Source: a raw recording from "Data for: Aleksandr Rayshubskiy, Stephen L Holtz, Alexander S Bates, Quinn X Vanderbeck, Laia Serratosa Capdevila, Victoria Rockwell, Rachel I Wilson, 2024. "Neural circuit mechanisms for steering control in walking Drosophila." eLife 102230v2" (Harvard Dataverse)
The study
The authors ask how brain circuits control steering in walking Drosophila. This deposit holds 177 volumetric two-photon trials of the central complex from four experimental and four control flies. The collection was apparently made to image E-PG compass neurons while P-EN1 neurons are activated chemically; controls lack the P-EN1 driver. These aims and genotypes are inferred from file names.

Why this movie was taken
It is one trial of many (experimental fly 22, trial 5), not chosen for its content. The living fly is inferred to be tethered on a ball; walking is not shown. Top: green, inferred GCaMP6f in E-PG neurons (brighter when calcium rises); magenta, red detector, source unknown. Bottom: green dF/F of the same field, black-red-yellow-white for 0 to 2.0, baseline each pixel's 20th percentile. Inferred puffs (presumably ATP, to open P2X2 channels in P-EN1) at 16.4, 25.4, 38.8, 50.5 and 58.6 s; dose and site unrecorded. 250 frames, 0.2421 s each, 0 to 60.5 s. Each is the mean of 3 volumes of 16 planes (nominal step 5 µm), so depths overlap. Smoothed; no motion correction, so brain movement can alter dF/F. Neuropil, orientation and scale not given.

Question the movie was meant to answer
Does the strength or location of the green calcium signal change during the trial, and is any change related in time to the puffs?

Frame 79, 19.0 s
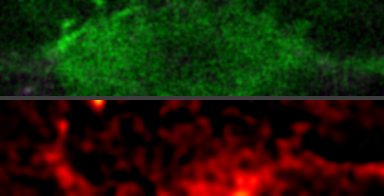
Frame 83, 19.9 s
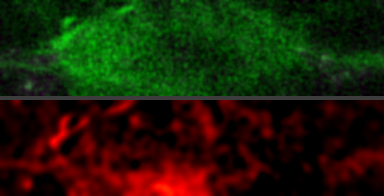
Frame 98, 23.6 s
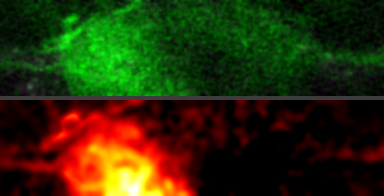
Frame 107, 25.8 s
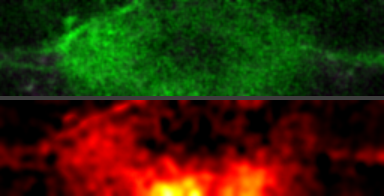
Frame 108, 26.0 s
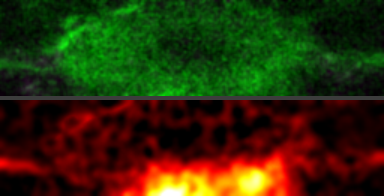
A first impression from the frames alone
Left and right output processes seem to take turns as the bump moves, and not simply by side. Seen: the process beside the bright flank brightens when activity is at the lower middle or between it and the bright flank (22.4, 26.0, 26.7, 44.0, 51.0, 56.6-56.9 s), and it is visible in raw GCaMP6f at several of these times. The process beside the stimulated flank brightens with that flank (17.3, 39.6, 51.8, 60.5 s). Unexpectedly, that same process also brightens at 24.1 s, when the bump fills the opposite, bright flank. The balance can switch within a frame (25.8 to 26.0 s) or a few frames (51.0 to 51.8 s). Established: E-PG axons leave the ellipsoid body, and neighbouring cells project to opposite sides of the brain. Inference: the process pair may report which side-specific E-PG set dominates, giving a finer position readout than the blurred, cropped ring and showing whether a puff drives one side's cells. The notes followed mainly one process.

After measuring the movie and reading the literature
Fibres beside the fly compass follow ring sectors
In all six recordings checked, thin fibres leaving the fly's ring-shaped compass light up when the activity bump passes a particular part of the ring; most prefer their own side, but in three recordings this does not fit a simple left-against-right readout.

Two tests needed for the strongest reading could not be run: tracing the fibres to the gall and naming their cell type. One control partly went against it: traces placed beside the fibres were also tuned to the ring in 12 of 18 cases. What follows is therefore about fibre signals, not proven single axons.

E-PG compass neurons form a ring of wedges, and each also sends an axon to the bridge and to a gall (established anatomy). The first reader saw two lateral processes that seemed to take turns and suggested a left-against-right readout.

The activity is real. The left fibre reaches dF/F of about 2 in repeated episodes against 0.08 in the first 16 s. It follows a lower-middle ring sector (r=0.81 after motion regression) and is quiet when its neighbouring flank is brightest. The right bundle rises with lower-right activity.

Turn-taking is not supported. The sides correlate at +0.24 to +0.30, or about zero after motion regression. At 25.8 to 26.0 s only the left changes. The right-hand rise at 24.1 s has the profile of a vertical shift and is equivocal.

Sector tuning repeats: 18 of 18 hand-drawn traces in 6 movies from 5 flies, with the same sector in both halves of the trial for 15 of 18; the red channel gives 1 of 18. Both control flies show it, one with no logged puff. Strands within one right-hand bundle prefer far-apart sectors in 2 of 6 movies, and in control fly02 both sides follow the same flank. Against a side-free rule, 8 of 12 right traces and 5 of 6 left traces prefer their own half of the ring. Main R1, fly22 trial 15 R2 and fly17 L are unstable.

Could processing produce this? Averaging 16 planes and 3 volumes, with smoothing, can mix strands and add ring light, which probably explains much of the off-strand tuning. It is less able to make right-hand strands follow a distant left flank (fly19). Trace choice and the cropped, tilted ring prevent assigning wedges.

My inference is that these are columnar, probably E-PG, axons carrying their own sectors. The source paper analyses only the ring in the passages read. The nearest paper, the connectome, predicts one-sector gall axons but shows no activity. Ten keyword searches found no recording of such fibres, which is thin evidence. This is an expected consequence of known wiring.

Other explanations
1. The process pair reports left- against right-projecting E-PG sets (first reader). ~0.1. For: neighbouring wedges project to opposite sides; most traces prefer their own side. Against: no antiphase in the main movie; strands within one side differ in 2 of 6 movies; in control fly02 both sides follow the same flank (L-R +0.53 and +0.56). Fine wedge alternation is untestable in a cropped, tilted ring.

2. Stray or out-of-focus ring light. ~0.08 as the whole cause, likely a contributor. For: off-strand controls tuned in 12 of 18; the own-side tendency. Against: main's left fibre is quiet while its neighbouring flank is brightest; fly19 R2 on the right follows the left flank.

3. Brain movement. ~0.03 for the sector tuning, ~0.6 for the 24.1 s right rise. Several traces correlated with vertical motion (up to r=0.54), but tuning survives regression.

4. Other columnar neurites (EL, P-EG) labelled off-target. ~0.2. Both exit to the gall region; not excluded.

5. Puff directly drives one side's cells. ~0.05. Controls without P-EN1 driver show tuned strands too (fly01 R1 r=0.67, fly02), with no consistent puff-locked change in fly01.

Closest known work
Nearest: PMC9477501 (Hulse et al. 2021; opened), connectome. Each E-PG links one ring wedge to one bridge glomerulus and the gall; wedges alternate sides; odd and even wedges go to dorsal or ventral gall. Same: it predicts one-sector signals in gall-bound axons. Differs: anatomy only, and the function of the gall motif is called unknown. Left as new: the activity of such fibres during bump movement, if they are these axons.

PMC5440168 (Turner-Evans et al. 2017; opened): E-PG morphology, and E-PG imaging in the gall of dissected brains during P-EN activation. Differs: no sector tuning of fibres in the passages read.

PMC6283239 (Wolff & Rubin 2018; opened): anatomy.

PMC12279373 (source; opened): same data, ring only.

PMC10881393 (opened): no match for gall. PMC12321575 (opened): no gall passage returned. PMC4704792 unavailable.

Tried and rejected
- Left-right antiphase: not found (+0.24, +0.30, then about 0).
- Right bundle also tuned to the left flank: not separable from movement.
- Traces of checks subtracted only a constant background; a check repeats them with a time-varying one. Main R2 then drops from r=0.63 to 0.23, and fly17 L moves from -67 to -22 deg.
- Fly19 R1-R2: -0.29 over all frames, -0.41 over still frames (circular-shift minimum -0.25). The -0.86 in a check is inflated because each strand falls in the other's background, so it is not used.
- Fly22 right R2 does not repeat between trials (-82 against 22 deg).
- Upper left strand as a second readout: an event exists, glare not excluded.
- Limits: traces were drawn by hand on mean and variability images; the sector is the best of up to 24, which the shift null includes; p cannot fall below 0.005; circular shifts are autocorrelated.

